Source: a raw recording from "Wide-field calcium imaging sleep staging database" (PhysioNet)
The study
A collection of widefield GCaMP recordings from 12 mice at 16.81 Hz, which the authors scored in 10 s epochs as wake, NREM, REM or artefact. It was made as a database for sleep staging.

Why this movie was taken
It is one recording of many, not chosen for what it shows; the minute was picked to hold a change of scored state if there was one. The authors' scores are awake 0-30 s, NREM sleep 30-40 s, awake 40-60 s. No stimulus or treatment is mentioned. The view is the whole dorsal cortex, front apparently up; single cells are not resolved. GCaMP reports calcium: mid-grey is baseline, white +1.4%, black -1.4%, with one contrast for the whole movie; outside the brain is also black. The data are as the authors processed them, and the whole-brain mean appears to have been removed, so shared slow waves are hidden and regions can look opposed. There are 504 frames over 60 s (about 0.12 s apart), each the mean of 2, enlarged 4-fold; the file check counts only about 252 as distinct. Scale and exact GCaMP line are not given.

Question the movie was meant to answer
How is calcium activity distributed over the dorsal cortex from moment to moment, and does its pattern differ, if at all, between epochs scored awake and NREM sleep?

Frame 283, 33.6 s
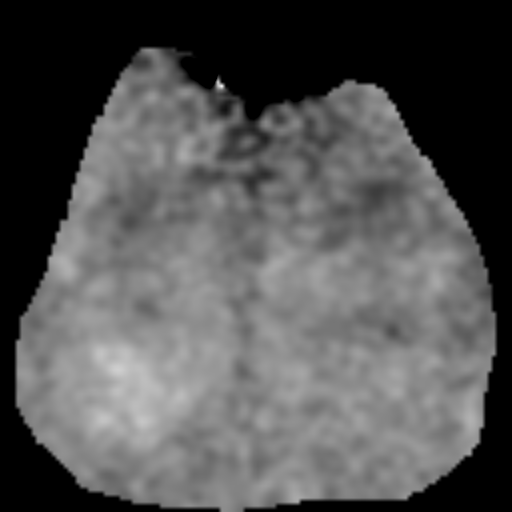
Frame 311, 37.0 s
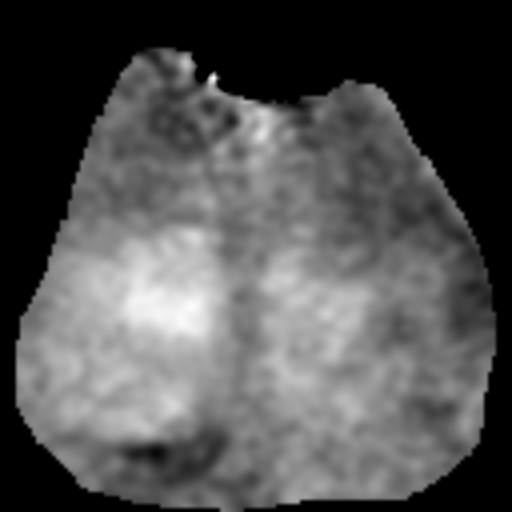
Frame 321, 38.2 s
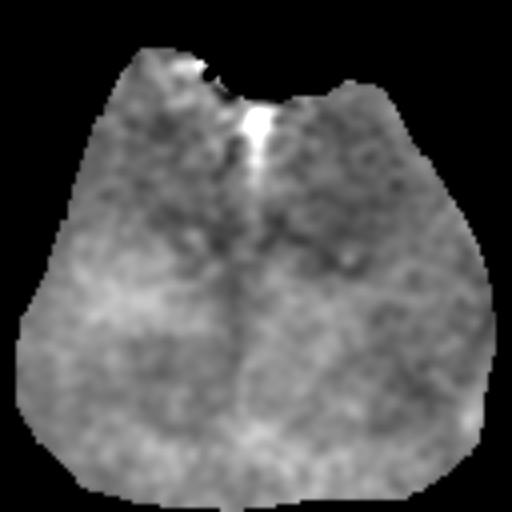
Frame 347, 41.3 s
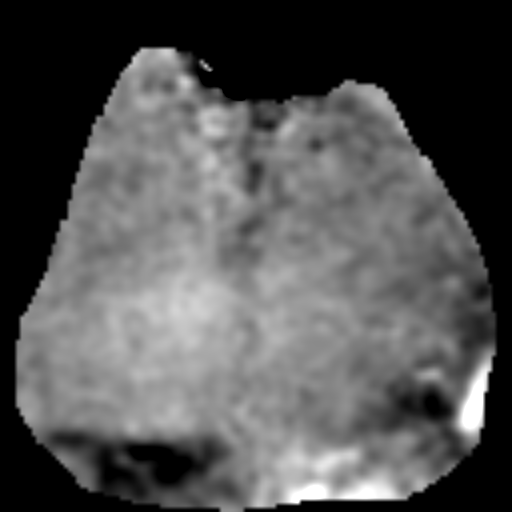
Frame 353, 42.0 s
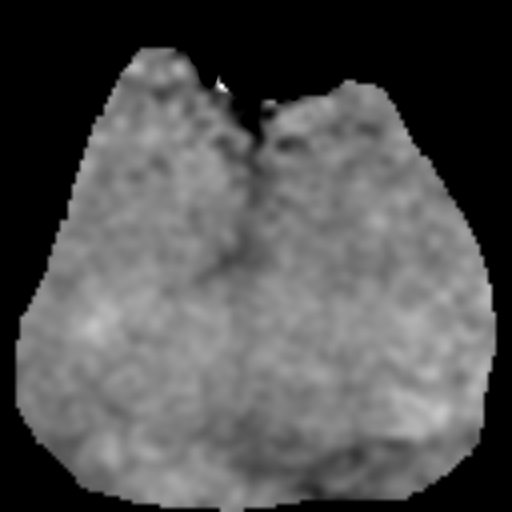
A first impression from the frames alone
Growing 1-2 Hz train of local bursts within one NREM epoch, resembling the isolated bursts in scored wake. Seen: bursts at the same visual-parietal centre recur at about 32.8, 33.3, 33.8, 34.6, 35.1, 35.4, 35.9 and 36.4 s. They grow from about +0.7-0.8% to about +0.9-1.1%, with matching smaller bursts across the midline. Single bursts with the same centre and soft edges occur in scored wake at 10.9 and 12.2 s. Known: NREM slow waves run at 0.5-4 Hz and many are confined to part of the cortex. Inference: local up states repeat here with growing recruitment, and the wake bursts may be single members of the same process in a drowsy mouse. The growth is not explained by the background. Mean removal could leave only the local excess of a wider wave. If only about 252 frames are distinct, the true step is about 0.24 s, so the shortest intervals are poorly resolved.

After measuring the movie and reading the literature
Visual cortex flickers repeatedly during a brief sleep
In the one 10-second sleep epoch of this minute, mirror-image spots in the left and right visual cortex of one mouse flared eight times in about four seconds; two single flares with the same map occurred while it was scored awake, and the apparent growth came from a slow rise underneath, not from bigger flares.

What is missing comes first. There is no EEG, muscle record, pupil or raw signal, and the whole-brain mean has been removed (its SD is 0.002%). A wider slow wave, strongest in visual cortex, could have left the spots described here.

Within that limit, the flickering is real. In one NREM epoch of one mouse, a fixed left visual spot peaks eight times between 32.8 and 36.3 s, half a second apart on average. All eight maps share the centre, and the mirror spot on the right moves with it (r 0.89). Edge signals differ in sign, size and shape. All 504 frames are distinct.

The claimed growth is not supported. Measured from neighbouring troughs, size shows no trend (rho -0.24, p 0.57); a slow plateau beneath the bursts rises and carries the peaks up. With eight bursts a small trend could be missed. Nor is a clock-like rhythm shown against autoregressive noise.

The claimed likeness to wake bursts holds in space. Both named wake bursts, at 10.8 and 12.1 s, match the centre within two pixels and the map at r above 0.8, and are at least as large as any in the train. They began from near baseline without the plateau or the anterior fall. So they resemble train members, but whether they are the same process is untested.

The train was seen in 1 of 6 movies. Single events of at least 0.5% with its map occur in Ms3 fc8 (six, five in NREM) and Ms5 (one), and not in Ms6 or two all-wake movies. Yet fc8 holds seven inverted events, so outside the train this is a fluctuating site rather than proven bursts. Its left-hand fluctuation is larger in NREM in 4 of 4 movies with both states, mostly by little, untested, and reversed at the right site in fc8. It also rises with the slow local level at left in those four, but that measure is partly circular and fails at right in fc8.

I read this as a normal low-arousal mode of visual cortex that was briefly stronger, about 55%. The nearest paper opened, PMC9653484, reports transient occipital activity in NREM and drowsy wake after the same mean removal, without correlation to EEG delta; calling these up states is therefore unproven. What remains as new is a single half-second train at a compact visual focus. Edge artefact rises at 40-42 s as scored wake returns, which fits an arousal without proving it. The deciding test is the unprocessed full recording with EEG and pupil. The dataset record reports none of this; the laboratory's papers were not found.

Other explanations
These overlap, so the figures need not sum to one.
1. Local NREM slow waves or up states (about 40%). For: about 2 Hz, focal, scored NREM. Against: no EEG or units; rhythm not shown; upward polarity not shown outside the train; PMC9653484 found no correlation of its components with EEG delta.
2. Local remainder of a wider slow wave after mean removal (about 25%). For: the whole-brain mean is pinned near zero (SD 0.002%), so a shared wave is invisible and a wave strongest in visual cortex would leave just such a spot. Against: only that the shape is compact, fixed and also seen singly. Not excludable here.
3. Visual or ocular drive (about 10%). For: visual location, stronger left. Against: bilateral; no stimulus mentioned. No eye video.
4. Motion, breathing, aliased heartbeat (about 3%). For: 2.4 Hz is near a breathing rate and a heartbeat near 10.8 Hz would alias there. The front midline correlates -0.45 with the bursts. Against: mirror foci away from vessels and edges; edges r -0.37, rms 0.034-0.038 against 0.068 over the minute.
5. Haemodynamic leakage: possible for the plateau (about 15%), unlikely for sub-0.5 s bursts; not testable here.
6. Interictal-like events (about 2%): small and several hundred ms wide; no electrical record.

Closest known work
NEAREST: PMC9653484 (Wang et al. 2022), passages opened. Same: cortex-wide GCaMP with global signal removed; transient visual/retrosplenial events about 0.9 s long; delta-band and slow power; occipital-up states in NREM and drowsy wake. Differs: a wide occipital/retrosplenial component, no half-second train of a compact visual focus in the passages read, and no correlation with EEG delta. Left as new: one such train, in one mouse.
PMC4686423, opened: local slow waves in drowsiness and sleep, induced via the thalamic reticular nucleus. Differs: electrodes and optogenetics.
PMC6342525, opened: NREM rhythms varying between mouse sensory areas. Differs: LFP, not visual cortex.
PMC5401891, opened: voltage-imaged slow waves; says that they occur in resting wake and may be local. Differs: emergence from anaesthesia, waves over half the cortex.
PMC6510533, opened: mirror-symmetric ongoing activity in widefield imaging. Differs: awake task.
PMC12894671, opened: spontaneous 5 Hz bouts in awake V1. Differs: faster, awake, voltage.

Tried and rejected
Growth of the bursts: not supported against neighbouring troughs. Clock-like rhythm: not supported against AR(1) noise. Duplicate frames: rejected. Motion as the main cause: edge signals differ in sign, size and map. State gating as a strong claim: withdrawn; fails at the right site in fc8, wake bursts lack the plateau, and the measure is partly circular. Purely upward bursts outside the train: inverted control finds about as many in fc8 (6 up, 7 inverted). Any-site search for other trains: top values lie mostly at edges, front and midline; it does find this train at 34.6 s, (35,98).
Limits: the template was built from the train, so its match to train bursts is in-sample; it uses Ms3 coordinates and is insensitive in other mice, so zeros there are weak. Ms3 fc5, Ms4 and Ms11 were not opened (five-movie limit). No searches were left at a check.

